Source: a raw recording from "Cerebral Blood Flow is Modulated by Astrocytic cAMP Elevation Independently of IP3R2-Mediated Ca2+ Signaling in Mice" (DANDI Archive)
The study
The authors ask whether raising cAMP in mouse cortical astrocytes changes blood vessel diameter, and whether calcium release through the IP3 receptor type 2 (IP3R2) is needed. Astrocytes express bPAC, a bacterial enzyme that makes cAMP under blue light, delivered by AAV.

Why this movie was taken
It is one of many recordings from IP3R2 knockout and wild-type mice given the same kind of light pulse, and was not chosen for what it shows. The mouse is an awake female IP3R2 knockout, about 15 weeks old. Somatosensory cortex is seen from above with a one-photon macroscope. Albumin-mScarlet labels blood plasma; astrocytes, cAMP and calcium are not shown. Left: fluorescence. Right: smoothed change from the first 14 s (mid-grey none, white brighter, black dimmer; -5% to +5%). Bright lines along both walls mean widening, dark lines narrowing, one of each movement. Blue light was on from 14.2 to 15.2 s; its leak into the camera can dim all vessels during the pulse. The clip runs 0 to 89.4 s, 0.6 s per frame, each averaging 3 raw frames, and is an excerpt of a longer recording. Small sideways shifts and broad brightness changes were corrected; slow, even vessel brightening can come from background bleaching. Scale not recorded; orientation may be rotated or mirrored.

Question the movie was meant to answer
In a mouse lacking IP3R2, does the width of any surface vessel change after the blue-light pulse, and if so which vessels, in which direction, when and for how long?

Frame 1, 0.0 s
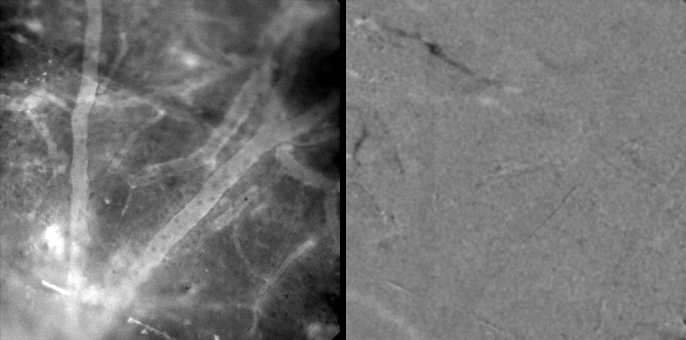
The system is the blood supply of the cortical surface in an awake mouse. Pial arteries and veins lie on the brain, and arterioles dive from them into the tissue. Albumin-mScarlet fills the plasma, so each lumen shows its own width: a broad trunk running obliquely, a long, fairly even vessel that converges with it at one end, and thinner branches between. Which are arteries is not labelled. Arterial smooth muscle sets calibre, contracting as its calcium rises and relaxing as it falls, whereas veins mostly follow passively. Unseen astrocytes wrap the penetrating vessels with endfeet and, in other work, release signals that can dilate or constrict them. Here blue light will make bPAC raise astrocytic cAMP. Without IP3R2, the main route for calcium release from the astrocyte's endoplasmic reticulum, any width change would have to arise largely by another path.

At this moment, 14 s before the pulse, the vessels are at rest. Most of the change map is flat, and both large vessels are within 1% of their baseline width. A dark, oblique streak crossing the long vessel, and shorter ones near the tissue edge, follow the courses of narrow vessels. They are dimmer than their own average, probably because packed red cells are displacing labelled plasma there, although slight movement of the overlying meninges could also do it.

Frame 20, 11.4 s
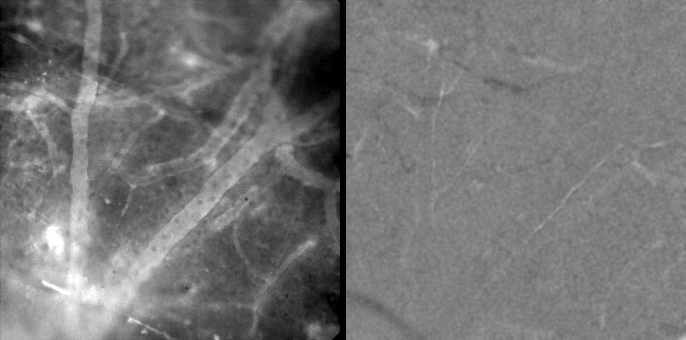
The resting arteries already fluctuate slightly in width, and astrocytic cAMP cannot be the cause because the blue light is still about 3 s away. At 9.6 to 10.2 s both walls of the long vessel move inward, narrowing it by about 3%; the trunk narrows by about 2% with it, and dark lines also mark thin branches. By 11.4 s the long vessel has rebounded to nearly 2% wider than its average, more on one wall. Inward movement of both walls in two vessels at once is a real, if small, calibre change rather than a sideways shift, and fits smooth-muscle vasomotion or a shared change in arousal or pressure. A light response must exceed this background of a few percent.

The narrow vessel crossing the long vessel, dark at first, fills from about 4 to 7 s as a bright front travels along it from the tissue edge, across the long vessel and toward the curved branch beside the trunk; by 11.4 s it is partly dark again. A front moving along a fixed course points to plasma replacing packed red cells in slow flow, in what is probably a meningeal or small venous vessel.

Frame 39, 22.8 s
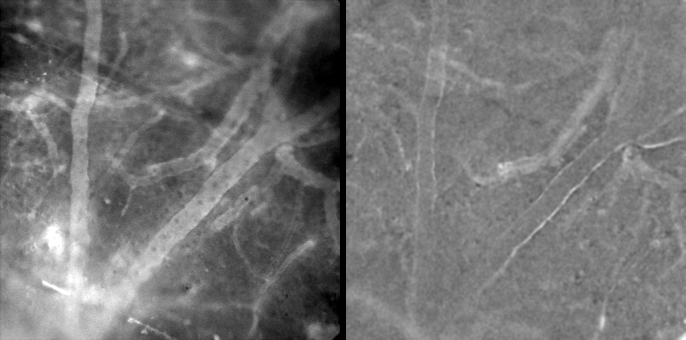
The surface arteries have begun to widen within 3 to 4 s of the light pulse, in an animal without IP3R2. The long vessel is still at or just below its resting width at 16.8 s, passes 3% wider at 18 s and reaches about 5% by 19.2 s; after a partial dip it peaks again near 21 s and is still about 4% wider at 22.8 s. The trunk follows the same course to about 7%, with both walls moving outward, and the thin side branch widens proportionally more. Both vessels now exceed any width seen before the light.

Unlike the earlier flicker, this lasts about 5 s. Two vessels changing together, each on both walls, fit arterial smooth muscle relaxing. The drive could be a cAMP-dependent astrocytic signal that does not need IP3R2, but arousal or movement remains possible, and so does light itself: in mice with no light-sensitive protein, blue light dilates surface arterioles while sparing veins (PMC5290324).

The curved branch beside the trunk dims during the pulse, as leaked light would make it do, then becomes brighter across its lumen from about 18 s without measurable widening. That suggests more labelled plasma, or less light absorbed by its blood, and fits a vein. The oblique mesh path brightened before the pulse, so it is not a light response.

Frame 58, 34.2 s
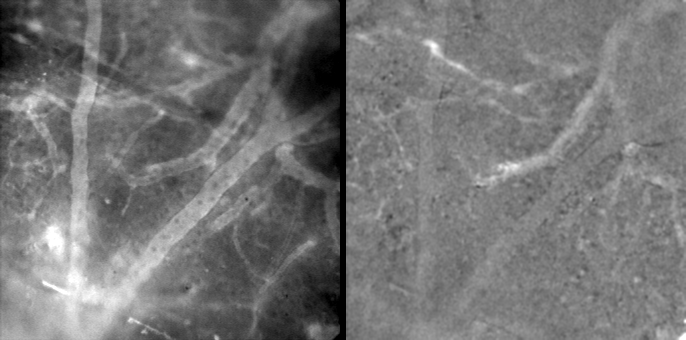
The arteries widen again, more strongly, and then recover fully. The long vessel is about 1% wider at 24 s, climbs from 25.8 s and peaks at 27.6 s, about 13 s after the pulse, when it is roughly 12% wider. The trunk peaks with it at 9 to 10%, both walls moving outward, and the side branches and the small vessel beyond the trunk join. By 30 s the long vessel is back to resting width, and at 30.6 s it dips about 2% below, no deeper than the fluctuation before the light, so this is not clear constriction.

Smooth muscle in both large vessels and their branches probably relaxed, then regained tone within about 3 s. Their shared timing and convergence suggest that they belong to one arterial tree. A light-triggered, IP3R2-independent signal, spontaneous vasomotion or arousal could produce this; one recording cannot separate them.

The curved branch beside the trunk does not widen. It stays bright across its lumen, increasingly so by 34.2 s, as a vein carrying more plasma or less light-absorbing blood would.

In the superficial mesh, bright and dark stretches lie end to end along the same paths at about 27 to 29 s, and plasma then fills other routes from 30.6 s. Packed red cells and plasma gaps are probably alternating in slow flow.

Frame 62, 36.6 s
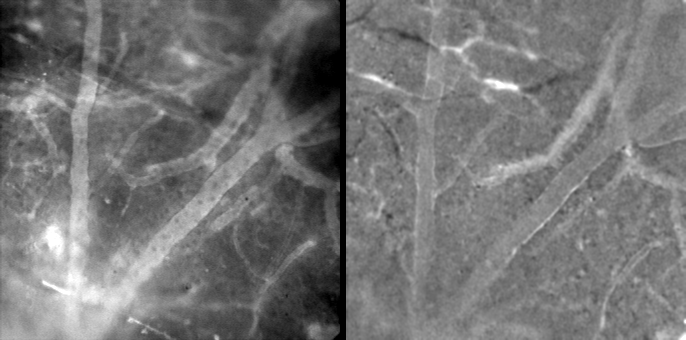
The arteries widen again, about 20 s after the pulse. The thin side branch rises first, well above rest at 34.8 s while the long vessel has hardly changed; by 35.4 s the long vessel is about 5% wider on both walls and it remains 4% wider at 36.6 s. The trunk widens by 4 to 6% in the same step, both walls moving outward although one looks sharper, and the small vessel beyond it joins.

The long vessel has now widened around 19 to 21, 27.6 and 35 s. Such recurrence resembles the vasomotion of the awake mouse brain, which comes in transient episodes at 0.05 to 0.25 Hz and is strongest in arterial walls (PMC12361817). This weakens the case for one sustained light response, though the pulse could have triggered or amplified the rhythm. Repeated arousal or movement could also do this.

The superficial mesh rearranges within 0.6 s, and bright and dark stretches again lie end to end along the same paths, as alternating plasma gaps and packed red cells in slow-flowing vessels would. The curved branch remains bright across its lumen.

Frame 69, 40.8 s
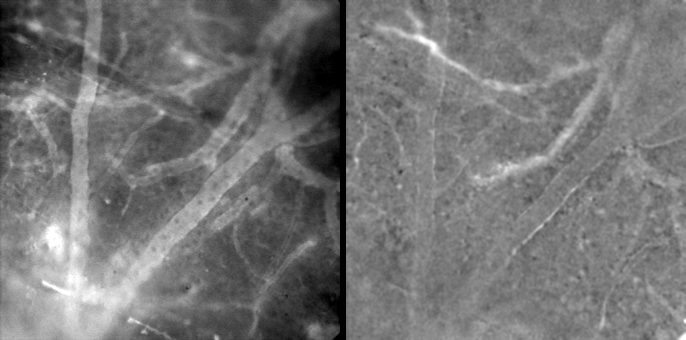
The arteries peak again and then partly regain tone. The long vessel, still about 3 to 4% wider at 37.2 s, rises to 6 to 7% at 38.4 to 39.0 s, about 24 s after the pulse began, and its side branch widens further. The trunk follows at about 5%, both walls outward. By 40.8 s the long vessel is still about 3% wider, so recovery is incomplete.

The main peaks, near 19 to 21, 27.6, 35 and 39 s, are unevenly spaced, so they fit irregular vasomotion or repeated arousal better than a strict rhythm. Neither shows that the light, or astrocytic cAMP, is responsible.

In the superficial mesh, bright stretches shift from several routes to one continuous path crossing the long vessel and reaching toward the curved branch, while thin loops beside the long vessel turn from dark to bright. This supports changing plasma and red-cell filling. The curved branch stays bright without widening and reaches its brightest so far at about 39 to 40 s, just after the arterial peak, as expected of a vein receiving blood that arterial widening has let through.

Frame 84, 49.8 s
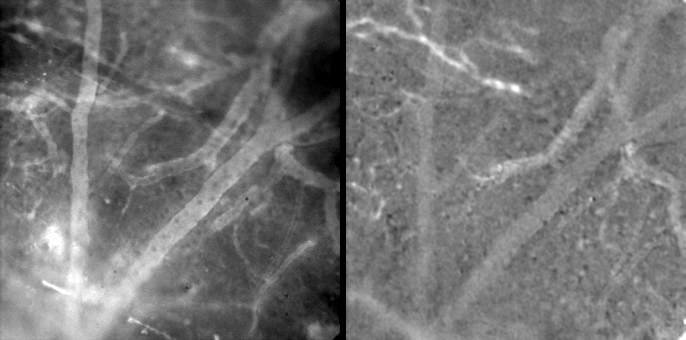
The arteries widen briefly once more, return to rest, and then show a smaller flicker. At 42.0 s, about 28 s after the pulse began, the long vessel and the trunk are each about 5% wider, with the side branches. The long vessel is back at its resting width by 44 to 45 s. At 46.2 s it widens by only 3%, with the trunk at 4% and the side branch proportionally more, and this is over in the long vessel within about 1 s. Smooth muscle probably relaxed and regained tone each time, which fits irregular vasomotion or arousal better than a sustained cAMP effect, though a light-triggered bout that is dying away remains possible.

Both large lumens drift evenly brighter without wall lines, which background bleaching can explain.

The superficial mesh keeps switching routes, including a second crossing path at 43.8 s, supporting shifting plasma and red-cell filling. The curved branch brightens to a local peak at 42.6 s, just after the arteries, and is a little dimmer by 49.8 s, without narrowing.

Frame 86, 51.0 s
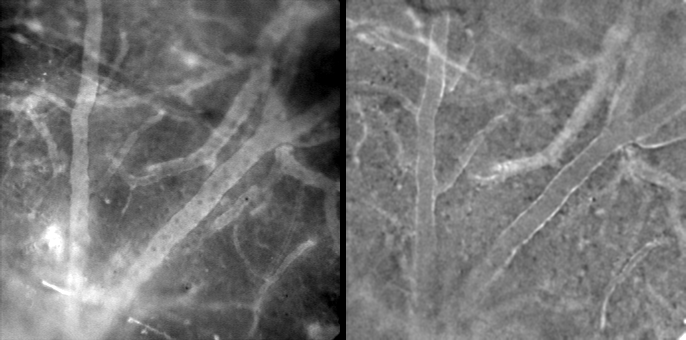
The arteries are widening again, about 37 s after the pulse began and some 3 s after the small flicker near 46 s died away. The thin side branch leads, widening clearly at 50.4 s; by 51.0 s the long vessel is 6% wider with both walls moved outward, along with its other side branches and the small vessel beyond the trunk. The trunk reaches about 7% with nearly equal movement of its two walls, so it widens rather than shifts.

This near-synchronous onset within about 1 s suggests a shared drive, such as vasomotion spreading through one arterial tree, or arousal or movement relaxing its smooth muscle. A simple pressure rise or a focus change is less likely, because the curved branch stays bright across its lumen without widening, which fits a vein. Renewed widening this late makes a single light-triggered bout less likely; recurrent vasomotion without IP3R2 fits better. The superficial mesh's brightest path fades as plasma filling shifts again.

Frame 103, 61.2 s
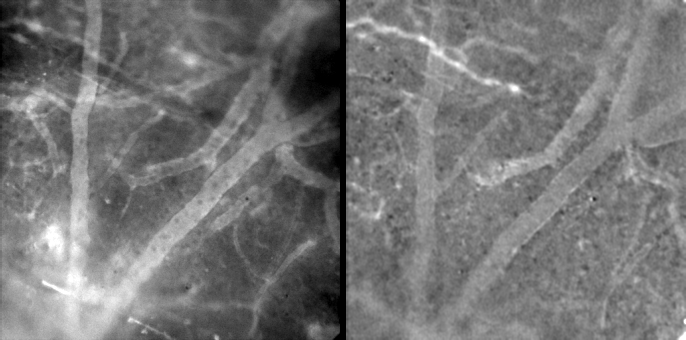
The arteries finish this widening and then flicker at low amplitude. The long vessel peaks at about 7% near 51.6 s, is still about 5% wider at 52.8 s and is back at rest by 54.0 to 54.6 s, with the trunk and side branches. Arterial smooth muscle probably regained tone within about 3 s, as in earlier episodes. From 55 to 61 s the long vessel then rises and falls by only 1 to 4%, near 55.8 and 58.8 s, while the trunk moves with it by up to 5% and the side branch by more. This looks like continuing weak vasomotion rather than rest, and not a lasting cAMP effect. No vessel shows sustained narrowing; even brightening of the large lumens can be bleaching.

The superficial mesh changes most. One path across the long vessel brightens from 54.6 s, a side loop fills at 56.4 s and fades by 59.4 s, and by 61.2 s the bright stretch stops abruptly short of the curved branch, which has dimmed somewhat. Plasma is probably being rerouted around slow or packed red cells, a change in filling rather than in arterial calibre.

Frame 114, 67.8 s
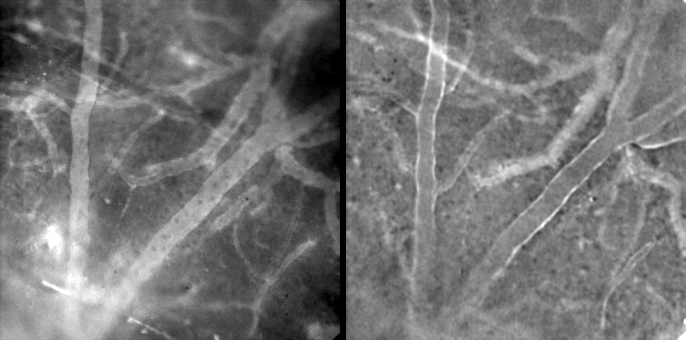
The arteries now widen strongly, about 53 s after the pulse began, following some 11 s of low-amplitude flicker. The long vessel is only about 1% wider at 65.4 s, reaches 7 to 8% by 66.6 s and peaks at about 12% at 67.2 s, matching its largest earlier episode; at 67.8 s it is just past the peak. Its side branches and the small vessel beyond the trunk join, and the trunk widens by 8 to 9% with both walls moving outward, although bright-dark pairing on the branch at its junction shows that branch also being shifted. Onset within about 1 s across both large vessels suggests shared arterial relaxation, perhaps from vasomotion, arousal or movement, rather than a slow cAMP effect. The curved branch does not widen, which argues against a passive pressure rise throughout the field. The late recurrence does not require IP3R2.

The mesh's bright path reconnects to the curved branch at 62.4 s, breaks at 63.6 s and is continuous again by 65.4 s. The branch's adjoining stretch brightens when the two connect, supporting a vein receiving plasma from the mesh.

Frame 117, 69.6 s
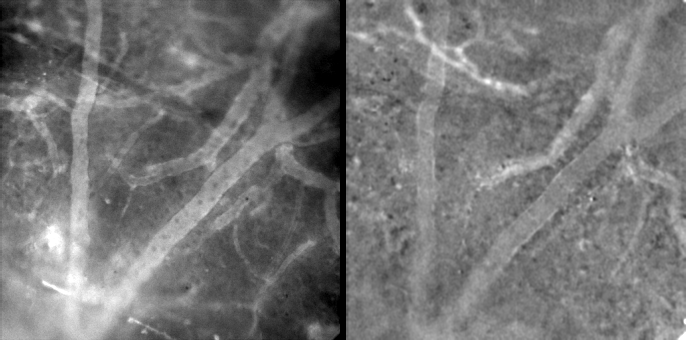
The long vessel and trunk return almost to resting width, ending a widening that lasted about 4 s. From its peak of 12% the long vessel falls to 7% at 68.4 s, 4% at 69.0 s and 2% at 69.6 s, and the trunk falls with it. The thin side branch and the small vessel beyond the trunk recover a few tenths of a second sooner. A smooth decline over more than 2 s, shared by both large vessels and absent from the curved branch, fits arterial muscle regaining tone better than a brief movement or focus change. It fits poorly with a lasting cAMP effect 54 s after the pulse began, and no vessel stays narrowed.

As the widening ends, the superficial mesh reroutes: a loop beside the long vessel fills at 69.0 s, a further branch appears by 69.6 s, and the path to the curved branch breaks. Mesh changes also accompanied the recoveries near 40 and 54 s, so body movement or intracranial pressure might drive both, although the mesh also switches between episodes. The curved branch stays bright but dims slightly, consistent with less blood arriving.

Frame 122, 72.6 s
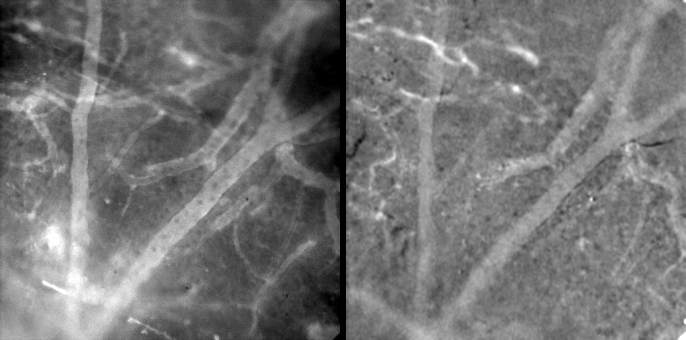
The long vessel and trunk stay near resting width after the last widening, ending slightly below it. Their lumens are evenly brighter than baseline, which bleaching can explain. By 72.0 to 72.6 s both are 1 to 2% narrower than at rest, with a dark line along one trunk wall and along a thin branch at its junction. A dip shared by two vessels is probably a slight rise in tone, but it is no larger than the fluctuation before the light and is not evidence of a constricting response. The junction branch may also be shifted as the trunk wall moves.

The superficial mesh again changes most. Its path toward the curved branch breaks up at 70.8 s and is almost gone at 71.4 s; a loop and side route refill by 72.0 s, and a second crossing appears at 72.6 s. A thin winding vessel on the other side of the long vessel also brightens from 70.8 s. Red cells and plasma are probably redistributing without any large change in arterial calibre. The curved branch remains bright at 71.4 s despite the lost path and dims slightly by 72.6 s, so the mesh is at most one of its sources.

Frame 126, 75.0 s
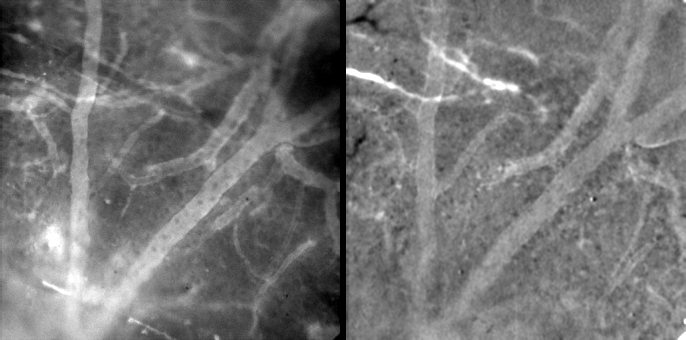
The arteries are starting to widen again, about 61 s after the pulse began and some 5 s after the last episode ended. The thin side branch begins to rise at 74.4 s, while the long vessel is still at rest; by 75.0 s the long vessel is about 3% wider, with faint bright lines on both walls, and the trunk about 2% wider. The small vessel beyond the trunk is also marked, though less distinctly new. One frame cannot establish a full episode, but this resembles the earlier shared onsets, so recurrent vasomotion or arousal remains likelier than a delayed cAMP effect.

In the mesh, the second crossing path fills progressively from the long vessel outward between 73.2 and 75.0 s, while the first fades, then refills toward the curved branch. Such a travelling front supports plasma replacing packed red cells, although it does not fix flow direction. The rerouting begins before the widening, so arterial calibre is not what sets it off.

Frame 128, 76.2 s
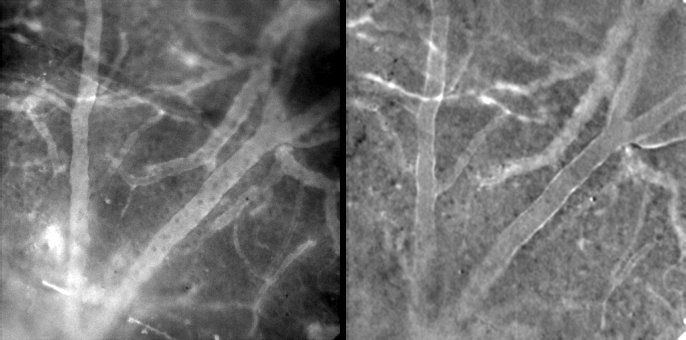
The arteries are now clearly widening, confirming the start suspected at 75.0 s, about 61 s after the pulse began. The long vessel is 6 to 7% wider at 75.6 s and 7 to 8% at 76.2 s, with both walls moved outward; its thin side branch is already just past its own peak. The trunk reaches about 6%, its two walls moving almost equally, so it widens rather than shifts, although bright-dark pairing at its junction branch shows that branch being displaced. Growth over about 1.5 s, led by the thinner branch, suits arterial relaxation spreading through one tree, through vasomotion or arousal, better than slow astrocytic cAMP signalling.

Meanwhile the mesh's second crossing path breaks up, and the first loses its outermost stretch while brightening in segments beyond the long vessel. By 76.2 s a fainter band reaches the curved branch, which brightens across its lumen without wall lines, consistent with a vein receiving more plasma rather than dilating.

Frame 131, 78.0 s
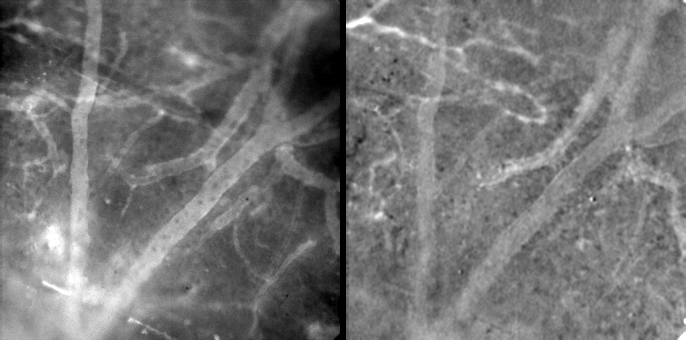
The long vessel and trunk return to near resting width, ending a widening that lasted about 3 s. The long vessel is still 5% wider at 76.8 s, 3% at 77.4 s and 1% at 78.0 s, and the trunk declines with it. The thin side branch falls sooner, having lost most of its extra width by 76.8 s. The bright line at the trunk's junction branch fades too, so its displacement followed the trunk's calibre. A graded recovery led by the thinner branch, about 63 s after the pulse, suits arterial muscle regaining tone and poorly suits lasting cAMP signalling.

The mesh reroutes with the recovery. Its former crossing at the long vessel's bend nearly vanishes by 76.8 s, while a path farther along fills, strengthens and forks beyond the long vessel by 78.0 s. Shared pressure or movement could link the two, although the mesh also reroutes at other times. The curved branch dims only slightly despite losing its bright connecting band, consistent with other inflow.

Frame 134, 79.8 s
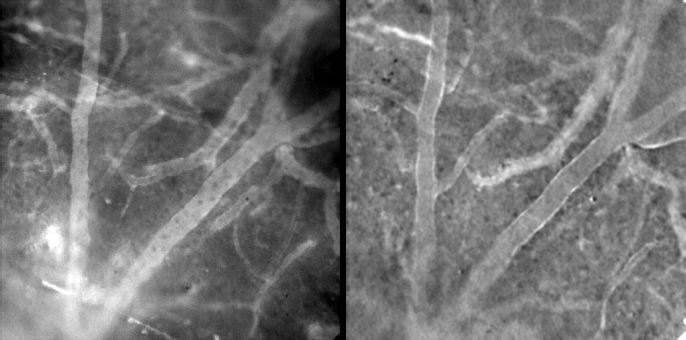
The arteries widen again about 65 s after the pulse began, only some 2 s after their last recovery. The thin side branch leads, already clearly wider at 78.6 s when the long vessel has barely changed. The long vessel is 4% wider at 79.2 s and 7 to 8% at 79.8 s on both walls, along with a short branch near its bend and the small vessel beyond the trunk. The trunk widens by about 6%, its walls moving nearly equally, while bright-dark pairing at its junction branch shows that branch being displaced.

The side branch led by a few tenths of a second in this rise and in each main rise before it, relative to each vessel's own excursion. That favours smooth muscle relaxing first in smaller branches, over pure movement. In awake mice, sensory-evoked dilation likewise travels upstream from arterioles to pial arteries (PMC7481125). Recurrence this close together fits arousal or vasomotion, not one cAMP response.

The mesh's crossing at the bend flashes at 78.6 s, then most routes dim as widening develops, leaving one stretch ending at the long vessel. Mesh rerouting is therefore not specific to recovery. The curved branch stays bright without clear wall lines.

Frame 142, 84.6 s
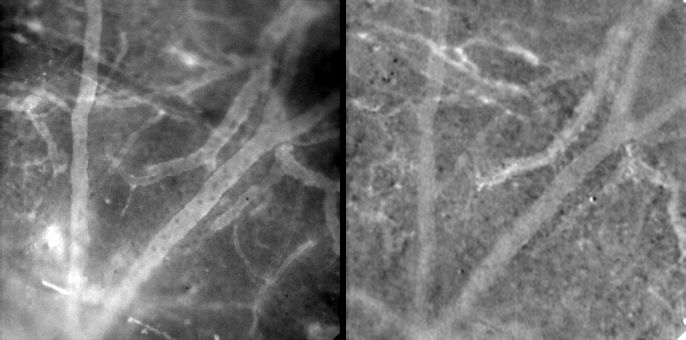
The long vessel and trunk regain their near-resting width, ending another widening that lasted about 3 to 4 s. The thin side branch has lost about half of its extra width by 80.4 s, when the long vessel is still 6% wider. The long vessel then declines through about 3.5% at 81.0 to 81.6 s to 1% by 83 s, with the trunk. The thinner vessel therefore leads recovery as it led onset, consistent with quicker tone in small arterial branches. No narrowing follows through 84.6 s, about 70 s after the pulse, so a lasting cAMP effect remains unsupported.

The mesh reroutes as width recovers: plasma extends across the long vessel by 80.4 s, breaks into side routes at 81.6 s, forms one path by 82.8 s and forks by 84.6 s. The curved branch flashes to its brightest at 80.4 s, about 0.6 s after the arterial peak, without widening. A delay like this fits a vein receiving blood released by arterial widening.

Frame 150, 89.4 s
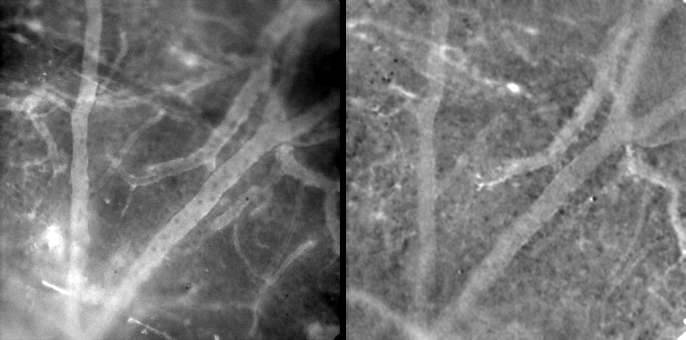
The arteries make only small movements until the clip ends, about 75 s after the pulse began. The long vessel dips about 1% below rest at 85.2 s, then widens by 2 to 3% at 86.4 to 87.6 s, with the trunk, before easing to 1 to 2% at 89.4 s. The thin side branch moves with them and proportionally more, brightening from about 86 s. This is weak vasomotion, close in size to the fluctuations before the light, rather than a lasting response. Even brightening of both lumens is what bleaching would produce.

In the mesh, plasma forms one continuous path at 85.2 s, splits into a loop and segments by 86.4 s, fades, then fills a small ring by 88.8 s. A compact bright spot at 89.4 s is probably a plasma pocket between red cells. Such rerouting at nearly steady calibre shows that large arterial widening is not required. The curved branch stays bright, without clear dilation.

Overall, widening without IP3R2 came in brief, repeated bouts from about 18 s, with no sustained dilation or narrowing. Vasomotion, arousal or movement could explain them; this recording cannot assign them to cAMP.

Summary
Pial arteries set their width through smooth-muscle tone, while veins mostly follow passively. Albumin-mScarlet shows each lumen in this awake IP3R2-knockout mouse. Before the 14.2 s pulse, the long vessel and trunk fluctuated together by only -3 to +2%. From about 18 s they widened together in bouts, both walls moving outward: the long vessel by 5–6% near 19–21 s, 12% at 27.6 s, 5–7% at 35–39 s, 5% at 42 s, 7% at 51–52 s, 12% at 67 s, and 7–8% at 76 and 80 s, with smaller flickers near 46, 55–65 and 87 s. The trunk peaked at 5–10%, and the side branch and a small vessel beyond the trunk joined. Each bout ended within seconds; dips below rest never exceeded those before the light. Shared timing, and the convergence of the two large vessels, suggest one arterial tree. A curved branch, probably a vein, brightened after the pulse without dilating. A superficial mesh repeatedly switched routes, probably as plasma and red cells redistributed. Vasomotion, arousal, movement or the light could explain the bouts.

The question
Partly. Yes, widths change after the pulse: the long vessel, the trunk and their small branches widen repeatedly and briefly, starting 3–4 s after light onset and recurring strongly until about 81 s. Peaks come at 27.6 and 67.2 s; wall lines are clear at 67.8 and 76.2 s, weaker at 36.6 s, and absent at 89.4 s. No vessel shows sustained widening or narrowing, and the curved branch does not dilate. So IP3R2 is not required for such dilations. Whether light or cAMP caused them is unanswered. The first bout follows the light closely, and another knockout mouse in this dataset also widened within about 3 s of its pulse and then again near 44 and 64 s, long after it. But the pre-pulse period is short, behaviour and cAMP are not shown, and there is no recording without bPAC, although blue light alone can dilate surface arterioles (PMC5290324).

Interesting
1. The superficial mesh switches paths within 0.6 s, sometimes as a filling front, as at 4–7 s. This could mean intermittent flow in meningeal or small venous vessels. I am fairly sure that filling changes; the vessel type is a guess. Faster imaging with labelled red cells, resolved in depth, would test it.

2. The thin side branch reached half of its excursion a few tenths of a second before the long vessel in all seven rises measured, and recovered sooner too, perhaps because smaller arterial branches relax first and dilation spreads upstream, as known for sensory-evoked dilation (PMC7481125). Confidence is moderate, because the lead is shorter than one frame. Fast line scans of both diameters with smooth-muscle calcium imaging would test the order.

3. The curved branch brightens from 18 to about 40 s and then plateaus, unlike the steady drift of the arteries, and its small fluctuations trail arterial width by about 0.6 s. Lower haematocrit, or better-oxygenated blood absorbing less mScarlet light, arriving after arterial dilation could explain this. I am fairly sure of the brightening and the lag, unsure of the cause. Oxygenation imaging with red-cell counts, plus light in mice without bPAC, would separate these.

